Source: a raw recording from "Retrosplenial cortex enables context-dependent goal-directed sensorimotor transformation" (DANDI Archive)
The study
Thirsty head-fixed mice learn to lick for water within 1 s of a brief single-whisker deflection, but only during one of two background noises. The authors image the left dorsal cortex to ask how context changes activity flow from sensation to movement.

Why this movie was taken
One of many sessions, not chosen for its content; a calcium-insensitive, light-only control. Awake mouse PB197, marker tdTomato (line inferred; probably no ChR2): changes reflect blood, movement or stray light, not calcium. One panel, widefield dF/F through the skull, black -1.9% to white +4.1%; single cells are not resolved. Anterior right, lateral up, midline along the bottom; the top right corner is outside the brain. Pixels 27.8 µm. Four successive 5 s trials are joined, so the picture jumps at 5, 10 and 15 s; each frame averages 5 raw frames (0.1 s). Pink noise (whisker rewarded). Whisker deflections at 1, 6 and 11 s; no stimulus at 16 s. Blue laser 1-2 s at x 16%, y 89%; 6-7, 11-12 and 16-17 s at a control site just off the left edge. Lick about 11.6 s, with water; no lick response in the other trials. Other movements are unlisted. Each pixel's 25th percentile is subtracted; no haemodynamic, motion or bleaching correction.

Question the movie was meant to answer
Without a calcium indicator, does brightness change around the whisker stimulus, laser or lick, and if so where and when?

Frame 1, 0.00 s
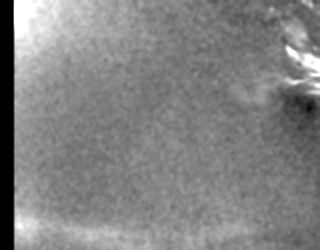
This is the left dorsal cortex of an awake, thirsty mouse, seen through the skull, with visual areas toward the back, whisker and other somatosensory cortex laterally, and motor areas toward the front. In mice trained on such tasks, a whisker deflection normally excites barrel cortex within tens of milliseconds, then whisker and tongue motor cortex, and can end in a lick. Here tdTomato cannot report that spiking, because its fluorescence does not depend on calcium. What can change is the haemoglobin absorbing light above it: active cortex dilates its arterioles over about a second, so blood volume rises and fluorescence usually falls. Brain movement and stray laser light can add faster changes. The trials test how large these non-calcium signals are around whisker, laser and lick.

The mouse is now in the rewarded pink-noise context, a second before the first deflection. Most of the cortex is nearly uniform, slightly above its low-percentile baseline, with no distinct barrel or motor focus. The midline, where the sagittal sinus runs, and the posterolateral corner are brighter, perhaps from lower blood volume or displacement. The sharp streaks at the anterolateral border, beside a dark frontal patch, suggest shifted edges, so the animal may already be moving.

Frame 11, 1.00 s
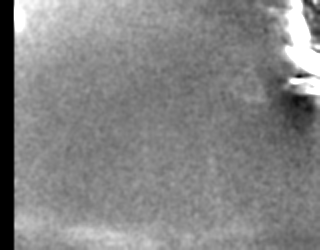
Before any stimulus, the frontal cortex along the anterolateral border already fluctuates. Its dark patch nearly vanishes by 0.2-0.3 s, while the adjoining tissue brightens, then returns and spreads along the border by 0.5-0.8 s. Swings this fast, next to fixed sharp edges, suggest small brain or tissue movements, although a local change in blood volume could contribute. A faint brighter line across frontal cortex, clearest at 0.5-0.8 s, is probably a surface vessel that has shifted or holds slightly less blood. The posterior end of the midline band dims.

At 1.00 s, as the whisker deflects and the laser comes on, the sharp edges just outside the anterolateral border flare abruptly, with thin dark edges beside the bright ones. The frontal and lateral cortex next to them dims slightly in the same frame. Paired edges and dimming neighbours are what displaced tissue gives, whereas scattered laser light would only add brightness, so the mouse has probably begun a startle-like movement. Barrel cortex shows no focus, and no new spot appears at the posteromedial laser target. Dilating arterioles would be too slow to produce the flare.

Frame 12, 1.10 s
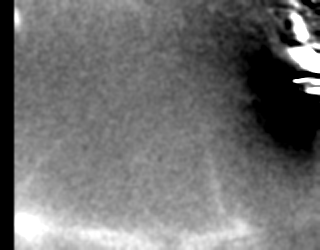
The mouse has probably made a startle-like body or face movement in response to the whisker deflection, the laser, or both, and its brain has moved under the skull. Within 0.1 s the frontal cortex beside the anterolateral border falls from a small dim patch to a broad area below the display minimum, shading gradually into the tissue behind it. Lateral cortex drops with it, by about 1.2 percentage points, so the loss runs along the outer edge of the hemisphere. Arterioles normally need several hundred milliseconds to dilate, so functional hyperaemia cannot explain this drop, and tdTomato cannot report spiking. Added laser light would not darken tissue.

At the same time, the midline sinus region and a line probably marking a frontal surface vein joining it brighten, as expected if vessels shift or briefly hold less blood. Early emptying is plausible, because large draining veins lose haemoglobin at the onset of locomotion, before cortical blood volume rises (PMC11931294). The brightest posterior midline spot lies just behind the laser target, so some laser light may contribute. Barrel cortex still shows no focus.

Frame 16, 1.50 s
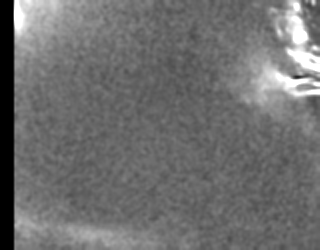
The brain is probably settling back as the movement that began around the whisker deflection ends. The frontal deficit persists through 1.3 s, retreating only slowly toward the anterolateral border. It then collapses within about 0.2 s and overshoots, leaving frontal tissue beside the border brighter than its surroundings. A reversal this quick fits tissue rebounding or moving again, whereas an arteriolar response would normally be still building half a second after the stimulus.

The midline sinus and the frontal vein joining it fade over the same period, so one displacement, perhaps with a brief shift of venous blood, could explain both ends of the pattern. The posterior midline spot also fades while the laser remains on, which weakens the earlier idea that steady laser light contributed to it.

Much of the remaining cortex darkens slightly. This could be early blood-volume rise or simply the end of the movement. Barrel cortex still shows no focus, while the posterolateral corner brightens, probably an edge effect.

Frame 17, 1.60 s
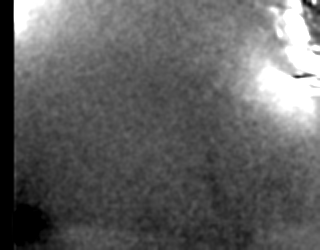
The brain is probably being displaced further, roughly opposite to the movement at 1.1 s, so my reading that it was simply settling back at 1.5 s now looks too mild. Within 0.1 s, frontal cortex beside the anterolateral border, which had already recovered to a slight excess at 1.5 s, climbs past the display maximum, and lateral cortex brightens a little too. The posterior midline, bright at 1.1 s, drops below the minimum, with weaker darkening across medial cortex. This reversed pattern at widely separated edges suggests a tilt or shift of the whole brain under the skull, probably from a body or face movement, since no lick response was recorded in this trial.

The frontal vein, bright at 1.1 s, now looks faintly dark, so blood refilling the veins and posterior sinus could deepen the medial loss, but arteriolar dilation is too slow for so abrupt a change. The dark spot lies just behind the laser target while the laser stays on, so steady added light cannot explain it. Barrel cortex still shows no separate focus.

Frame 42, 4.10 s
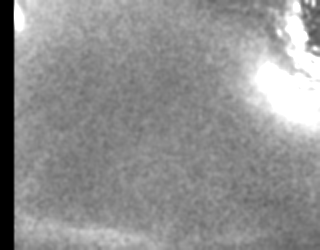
The cortex is probably going through a slow blood-volume cycle, with faster brain movements on top. Most of the tissue darkens further until 1.9 s, nearly a second after the whisker deflection, then brightens by almost 3 percentage points to a maximum near 3.3 s, and has lost about a third of that gain by 4.1 s. This timing fits arousal- or movement-linked dilation followed by reduced blood volume, and strengthens the haemodynamic reading of the darkening first seen at 1.5 s. Laser offset at 2 s would remove light, so it cannot explain the brightening.

The frontal vein is dark from 1.7 to about 2.3 s, and by 3.2-3.6 s it and other thin branching lines, probably pial vessels, are bright. Vessels that follow the broad change so closely are probably filling and then emptying, though a focus change could also reverse their contrast. The posterior midline deficit outlasts 2.4 s, so sinus blood may contribute more than I suggested, but its brief partial return at 3.7 s keeps movement possible.

Frontal cortex beside the anterolateral border instead swells and shrinks in brightness repeatedly, too erratically for one vascular response. Barrel cortex shows no separate focus, so the slow change is not whisker-specific.

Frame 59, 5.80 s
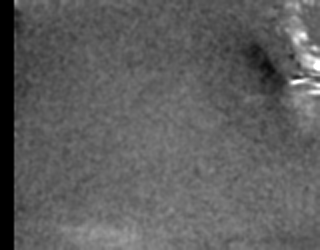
Cortical blood volume is probably rising again as the first trial ends. Most of the broad darkening that began after 3.3 s is over by 4.4 s, but a thin frontal line running toward the midline keeps turning darker until 4.9 s, and the sinus region dims. This is probably a surface vein filling with blood after the tissue has, the same vein that was bright near 3.4 s, although a shift or focus change could also darken it. With no new stimulus or laser, this points to arousal or movement.

The second trial starts at 5 s, so its different starting pattern, with the dark vein gone, is not a continuous response. Its posterolateral corner switches from bright to dark by 5.2 s, and the frontal excess shrinks, then becomes a small deficit between 5.5 and 5.8 s. Such fast changes at separate edges suggest the brain is moving under the skull. Because this reversal precedes the deflection and laser, it weakens my attribution of the 1.1 s frontal drop to a stimulus-evoked startle: spontaneous movement can produce similar swings.

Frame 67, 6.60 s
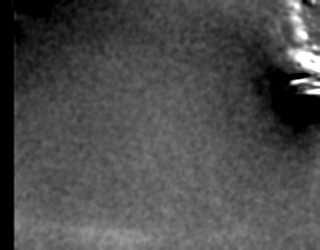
The mouse has probably made the same startle-like movement as in the first trial, tilting or shifting its brain under the skull. The edges outside the anterolateral border flare in the first frame after whisker deflection and laser onset, as they did then. A small frontal deficit was already present at 5.9 s, but by 6.1 s it has spread far below the display minimum. The midline sinus region and the frontal vein joining it brighten with it. A second step at 6.3 s nearly doubles the frontal deficit, which is largest at 6.4 s, while lateral cortex turns dark. The midline peaks at 6.3 s and then retreats almost completely by 6.5 s, the frontal deficit more slowly. This repeat restores some of the confidence in a stimulus-evoked movement that I lowered at 5.8 s, though whisker and laser still cannot be separated.

The posterior midline spot returns with the laser at the control site and fades while it stays on, again arguing against steady laser light. Lateral and especially posterolateral cortex stays dark at 6.6 s, from residual displacement or perhaps early blood-volume rise. Barrel cortex shows no focus.

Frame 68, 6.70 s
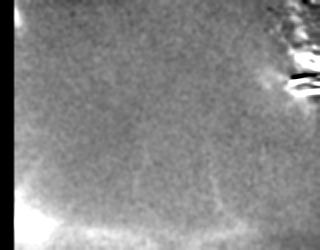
The brain has probably snapped back from the displacement that began around the second whisker deflection. Within 0.1 s the frontal deficit beside the anterolateral border gives way to a slight excess, and the posterolateral corner flips from dark to bright. That corner reversed too fast for blood to clear, so I withdraw early blood-volume rise as the explanation for its darkness at 6.6 s.

This roughly repeats the first trial's rebound, which came 0.5-0.6 s after deflection and here comes at 0.7 s. However, the posteromedial corner now flares beyond the display maximum, whereas the posterior midline darkened then, so the movement is not a stereotyped tilt. Nearly all the cortex also brightens, and the midline and frontal vein stand out as bright lines, pointing to a shift or focus change. Laser light from the control site just beyond the posterior edge may contribute to the flare, but steady light cannot explain its onset 0.7 s after the laser began unless movement redirected it. Barrel cortex still shows no focus.

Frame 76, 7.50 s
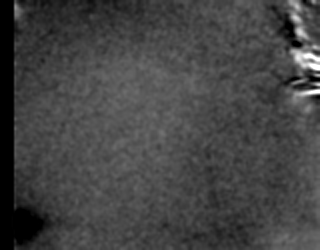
The brain probably keeps rocking under the skull for almost another second. Frontal cortex beside the anterolateral border brightens strongly by 6.8-7.0 s, then loses that excess by 7.2 s. The posteromedial corner follows a different course: it flares at 6.8 s, shrinks at 7.0 s, flares again by 7.1-7.2 s and falls below the display minimum at 7.5 s. Because the second flare comes after the laser goes off at 7 s, the direct laser contribution I allowed at 6.7 s now looks unlikely.

From 7.2 s nearly the whole cortex darkens, least in its centre. The first trial also darkened broadly, reaching its minimum about 1 s after deflection, so some arousal- or movement-linked arteriolar dilation is possible in both. However, most of this drop takes only 0.2-0.3 s, and the veins are not dark lines at its deepest, as they were during the first trial's darkening. A shift or focus change therefore probably accounts for most of it. Barrel cortex still shows no focus.

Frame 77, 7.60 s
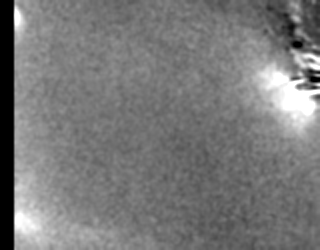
The mouse has probably moved again, and its brain has shifted abruptly under the skull 1.6 s after the whisker deflection and 0.6 s after the laser went off. Within 0.1 s, frontal cortex beside the anterolateral border rises past the display maximum in a broad patch that fades into the tissue behind it. The posteromedial corner flips from below the display minimum to bright, the posterolateral corner brightens, and nearly the whole cortex lightens by about 1 percentage point. With no stimulus or laser at this moment, the movement looks spontaneous.

Frontal and posterior edges now gain together, unlike the opposed changes at 1.1 and 1.6 s, so a simple tilt fits poorly. The brain may instead have moved toward or away from the skull, changing focus and light collection. Blood could not clear this fast, so the darkness at 7.5 s was mostly brain position and is not good evidence for arteriolar dilation. Barrel cortex still shows no focus.

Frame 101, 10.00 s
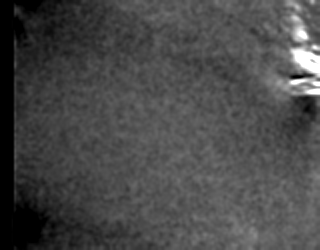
Blood probably drains from the cortical surface veins over about a second, while faster brain movements continue independently. The cortex darkens between 7.8 and 8.0 s, most in its centre, reaches its lowest at 8.3 s and lightens again through 9.2-9.6 s. The midline sinus region, the frontal vein joining it and a second, more posterior curved vein brighten gradually after 7.6 s, stand out from 8.4-8.6 s and stay bright until the trial ends. These lines lack obvious paired dark edges, so reduced blood volume fits better than sideways shift, though a focus change could contribute.

Lateral cortex flickers, brightening near 7.8, 8.1 and 8.6 s, too fast for blood, so the mouse is probably making repeated small movements. Frontal cortex beside the anterolateral border shows a compact deficit at 8.2-8.8 s, then rises beyond the display maximum by 9.1-9.2 s, as the posterolateral corner turns dark. The veins stay bright through this reversal, which weakens my idea that one displacement explains both. With no new stimulus or laser, the movement looks spontaneous. Barrel cortex shows no focus.

The third trial begins at 10 s, so its dark posterior corners and absent veins are a new starting state, not a response.

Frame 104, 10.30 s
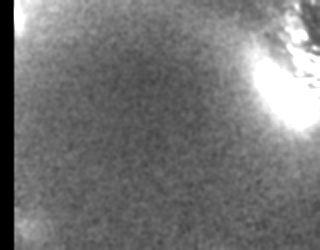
The mouse is probably moving spontaneously, and its brain is shifting or rolling under the skull 0.7-1 s before the third whisker deflection, with the laser off. Frontal cortex beside the anterolateral border goes from a slight deficit to beyond the display maximum within 0.1 s, and the bright area widens through 10.3 s. The posteromedial corner follows, rising from below the minimum to bright by 10.2 s and then fading, along with a faint midline brightening. The posterolateral corner brightens last and is strongest at 10.3 s, as lateral cortex lightens. Central cortex, including the likely barrel area, changes much less and shows no focus.

These staggered edge changes suggest a motion that changes direction, and they are too fast and too unevenly timed for blood draining from the cortex. The posteromedial flare without laser supports ruling out direct laser light at 6.7 s. This frontal swing is as abrupt as the post-stimulus ones, though both run off the display range and their full sizes are unknown. Its sign is opposite to the deficits at 1.1 and 6.1 s, so it does not by itself rule out an evoked startle.

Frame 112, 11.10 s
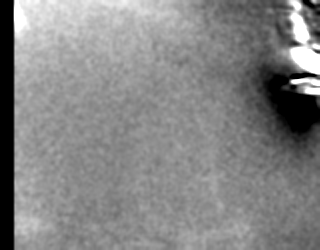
The mouse has probably made the same startle-like movement for a third time, shifting its brain under the skull just after the whisker deflection and laser onset. The spontaneous frontal excess peaks by 10.4 s, collapses by 10.6 s and is gone at 10.8 s. A slight deficit appears by 11.0 s, then plunges below the display minimum within 0.1 s as the anterolateral border flares. Some drift therefore preceded the jump, but three similar abrupt drops make a stimulus-locked movement more convincing. The drop comes about half a second before the lick, and also occurred in trials without one, so licking itself is not its cause. Whisker and laser came together all three times, so neither can yet be named as the trigger.

From 10.4 to 11.1 s most of the cortex lightens gradually, with lateral cortex leading. Falling blood volume could contribute, although displacement may explain the uneven pattern. The frontal vein and posteromedial corner brighten only weakly, and barrel cortex shows no focus.

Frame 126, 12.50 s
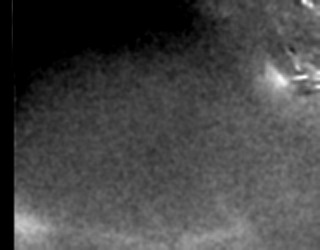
The mouse licks and drinks during this interval, and its brain probably shifts to a new position under the skull. The startle-like displacement grows before the lick: the frontal deficit is broad by 11.3 s and widest at 11.5 s, while the midline sinus and three surface veins brighten. The veins fade by 11.8 s and the frontal deficit retreats, then flips to a brief excess at 12.0 s, as the posteromedial corner flares again. This rebound comes 0.3-0.5 s later than in the first two trials, perhaps because licking prolongs the movement.

After the lick, lateral cortex brightens briefly at 11.7 s, then falls by almost 4 percentage points within 0.4 s. By 12.1-12.3 s a broad posterolateral band is below the display minimum, and it is still there at 12.5 s. Blood volume cannot change this fast, so jaw, tongue or postural movement is probably holding the brain tilted. Laser offset explains it poorly, because the fall begins before 12 s and lies far from the posteromedial site. Central cortex also dims gradually from 11.3 s, which allows some arousal- or lick-linked rise in blood volume. No barrel focus appears, but in a calcium recording this lateral loss could pass for suppressed activity.

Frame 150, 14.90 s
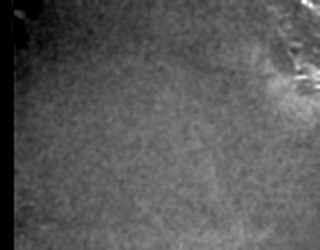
The mouse's brain is probably returning slowly from the position it took around licking and drinking, while smaller movements continue. The part of lateral cortex below the display minimum halves by 13.0 s, holds there until about 14.1 s and then shrinks toward the posterolateral corner. By 14.9 s only a small remnant is that dark, but the lateral band is still dimmer than the rest of the cortex. A loss that developed within a few tenths of a second but has not fully cleared almost three seconds later fits a held jaw or body posture that gradually relaxes, though slow clearance of extra blood may contribute. The central cortex is also slightly lighter by 14.9 s, so the modest rise in blood volume I allowed after the lick may be reversing.

Frontal cortex beside the anterolateral border follows a separate course: its excess fades by 13.3 s, surges past the display maximum at 14.3-14.4 s, just as the lateral band starts to clear, and mostly collapses by 14.9 s. With no stimulus or laser then, this is probably another movement, and one rigid tilt cannot explain both edges. The posteromedial brightness, still present half a second after laser offset, fades by 13.7 s, so it was not direct laser light. Barrel cortex shows no focus.

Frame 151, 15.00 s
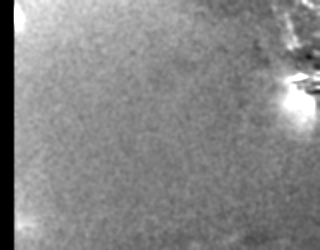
The fourth trial starts here, so the apparent one-frame recovery of lateral cortex is a splice between trials. It cannot show how the posture or blood volume left after licking finally resolved. The mouse probably enters this trial with its brain already displaced under the skull. Frontal cortex beside the anterolateral border holds a compact excess well beyond the display maximum, and the posterolateral corner is also bright, with no whisker stimulus or laser for another second.

Most of the cortex sits moderately above its low-percentile baseline, most of all posterolaterally. Lower blood volume could contribute, but one frame cannot separate that from a different brain position or focus. The midline sinus and frontal vein do not stand out as bright lines, which gives no specific support for drained veins. A small posteromedial patch is bright with the laser off, so brightness there at 16 s would not by itself indicate laser light. Barrel cortex shows no focus.

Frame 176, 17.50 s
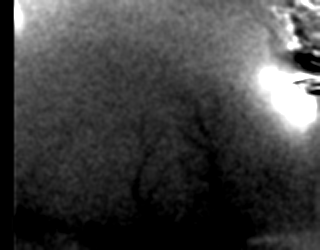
In this trial the laser alone is not followed by the startle-like brain shift. The edges outside the anterolateral border, which flared at each whisker deflection, stay still at 16.0-16.2 s. Frontal cortex beside the border, deeply dark at this time in the three whisker trials, is instead above the display maximum, an excess that was already growing before the laser and continues through 17.1 s. Although this is only one trial, and starts from a different brain position, it now favours the whisker deflection as the trigger, which earlier notes left unresolved. The posteromedial corner gains no bright spot during the laser, further evidence against direct laser contamination.

Cortical blood volume is probably rising. The midline sinus region and frontal vein darken by 15.4 s, partly recover around 16.2 s, then darken strongly by 17.5 s, when a second, more posterior vein also turns dark. From 16.6 s nearly the whole cortex darkens with them; lateral cortex falls by about 2 percentage points too, and only looks spared because it started brighter. Dark veins that follow their branching suggest venous filling, perhaps with arousal or movement, although focus may contribute. The vein darkening began before the laser, and the broad fall before the laser went off, so laser offset cannot explain them. Barrel cortex shows no focus.

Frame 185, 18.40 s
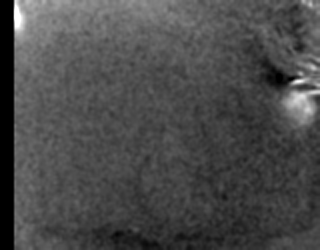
The cortical veins are probably emptying slowly, with no stimulus or laser. The broad medial darkness shrinks to a band along the midline sinus by 17.8 s. The frontal vein and the more posterior one are darkest at 17.7-17.8 s, slightly after the tissue, then fade steadily, and by 18.4 s they keep less than half of that contrast in an almost uniform cortex. A decline over most of a second fits venous drainage after arousal- or movement-linked filling.

A sudden change in the sharp edges outside the brain at 18.4 s shows that the mouse has also moved, and the posterior midline lifts in the same frame. The veins make no matching jump, so movement explains the midline better than the veins' fading, though refocusing could contribute to both.

Frontal cortex beside the anterolateral border loses most of its excess by 18.0 s, before the veins clear. Its lateral part then falls below baseline while the adjacent medial part stays bright, as expected from displaced structure rather than one vascular response. Barrel cortex shows no focus.

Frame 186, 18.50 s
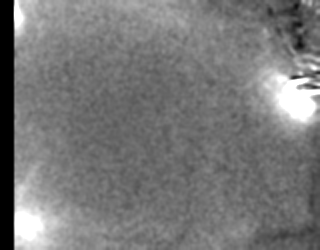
The mouse has probably moved abruptly, shifting its brain under the skull 1.5 s after the laser went off and with no whisker stimulus in this trial. Within 0.1 s, frontal cortex beside the anterolateral border rises far beyond the display maximum, including the lateral part that had just been below baseline. The posteromedial corner flares from near baseline at the same time, and nearly the whole cortex lightens, by about 1.6 percentage points along the midline but only 0.5-0.7 in lateral and barrel cortex.

Joint gains at the frontal and posterior edges resemble the spontaneous jump at 7.6 s, so a change in depth, focus or light collection fits better than a simple tilt. The posteromedial flare matches the one at 6.7 s but comes long after laser offset, so movement alone can produce it.

The last of the dark band along the posterior midline also vanishes, too fast for blood to drain, so that remnant probably owed much to brain position; only a faint dark line persists near the anterior midline. Barrel cortex shows no focus.

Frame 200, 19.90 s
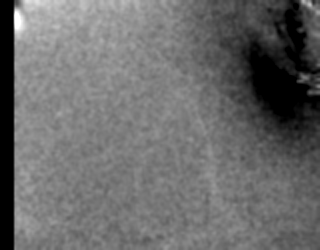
The mouse probably makes another spontaneous movement that carries its brain back the opposite way under the skull, while cortical blood volume may be falling. Frontal cortex beside the anterolateral border peaks near 18.7 s and loses part of its excess by 19.2 s. Its lateral part flips below the display minimum by 19.4 s, and the deficit widens to 19.8 s and persists. This happens more than two seconds after laser offset, without whisker deflection or lick. It occupies the same place as the post-whisker drops, but it builds over about half a second, stays compact and comes with no flare of the outer edges or midline. The whisker-trial drops covered several times more frontal cortex within 0.1-0.5 s, so their form as well as their timing sets them apart, although a slow drift can clearly make a small deficit here.

Most of the cortex lightens from 19.2 s, especially posterolaterally, and the frontal vein, dark at 18.0 s, becomes a faint bright line. Continued venous emptying fits, but the vein emerges as the frontal deficit forms, so displacement or focus probably contributes. The posteromedial flare fades, partly recovers and is nearly gone by 19.9 s. Barrel cortex shows no focus.

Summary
In awake cortex expressing tdTomato, fluorescence does not follow spiking. It changes when haemoglobin absorbs more or less light, or when the brain moves under the skull. Both probably operated here.

Fast swings were largest in frontal cortex beside the anterolateral border, often with opposite or joint changes at the lateral and posterior edges. Frontal brightness dropped by 1.1, 6.1 and 11.1 s, just after whisker deflection and laser onset, as the edges outside the brain flared, and rebounded at 1.5-1.6, 6.7 and 12.0 s. Swings also came without stimulus, including excesses at 7.6, 10.1-10.3 and 18.5 s and smaller, slower deficits at 8.2-8.8 and 19.4-19.9 s. Such speed suggests movement.

Slower changes spread over most of the cortex, darkening until 1.9 s and brightening to 3.3 s. Surface veins changed with them in the first and last trials: dark near 1.8 s, bright at 3.2-3.6 s, dark again by 4.9 s, and darkest at 17.5-18.0 s. In the second trial they stayed bright at 8.4-9.9 s while the tissue fluctuated. This fits changing venous blood volume, though focus may contribute. After the lick near 11.6 s, lateral cortex darkened within 0.4 s, by 12.1 s, and had not fully recovered at 14.9 s. No separate barrel focus appeared.

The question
Yes: brightness changes without a calcium indicator, around the whisker stimulus and lick but not detectably with the laser. Frontal cortex dropped within about 0.1 s of all three whisker-plus-laser onsets, over two to eight times the area of the stimulus-free deficits. Nothing moved at 16.0-16.5 s with laser alone. Other recordings from this mouse agree: a similar drop followed one whisker deflection and two tones that led to licks, two of these three without laser, and a second laser-only trial gave none. Two whisker deflections in the unrewarded noise, both with laser, gave only weak, brief drops. The trigger is therefore probably a salient stimulus and the movement it starts, not the laser and not whisker input specifically. The lick was followed by lateral darkening (from 11.9 s), but occurred once. I saw no steady light at the laser target inside the field, and posteromedial flares also came with the laser off (7.2, 18.5 s). Earlier tdTomato controls likewise showed no clear whisker response but some positive midline and frontal signals (PMC8285666). Many frontal and edge changes exceed the display range, so their full size is unknown.

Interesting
First, the three whisker trials share a frontal drop and a rebound 0.5-1.0 s after deflection. This could be a startle, or an orofacial movement that prepares a lick, displacing the brain. I am fairly sure of movement, and moderately sure that the stimulus rather than the laser triggers it. The weak drops in unrewarded noise raise the possibility that context gates the movement, which would mimic a context effect on activity, but the trials are few. Face and body video, image registration and many randomised whisker-only, laser-only and blank trials in both contexts would test it.

Second, the midline sinus and frontal vein alternate between bright (3.4, 8.4-9.9 s) and dark (1.8, 4.9, 17.5-18.0 s), partly independently of frontal swings. They could be emptying and filling with arousal or movement; in walking mice, draining veins lose haemoglobin before cortical blood volume rises (PMC11931294). Confidence is moderate, because focus could mimic this. Two-wavelength reflectance imaging with pupil tracking would separate blood volume from focus.

Third, lateral cortex darkened after the only rewarded lick and recovered slowly, which in a calcium recording could pass for suppression. It fell too fast for blood, so held jaw or body posture is the likelier start, with vascular filling possibly prolonging it. Confidence is low from one lick. Aligning many rewarded and spontaneous licks to jaw video and haemoglobin signals would test it.

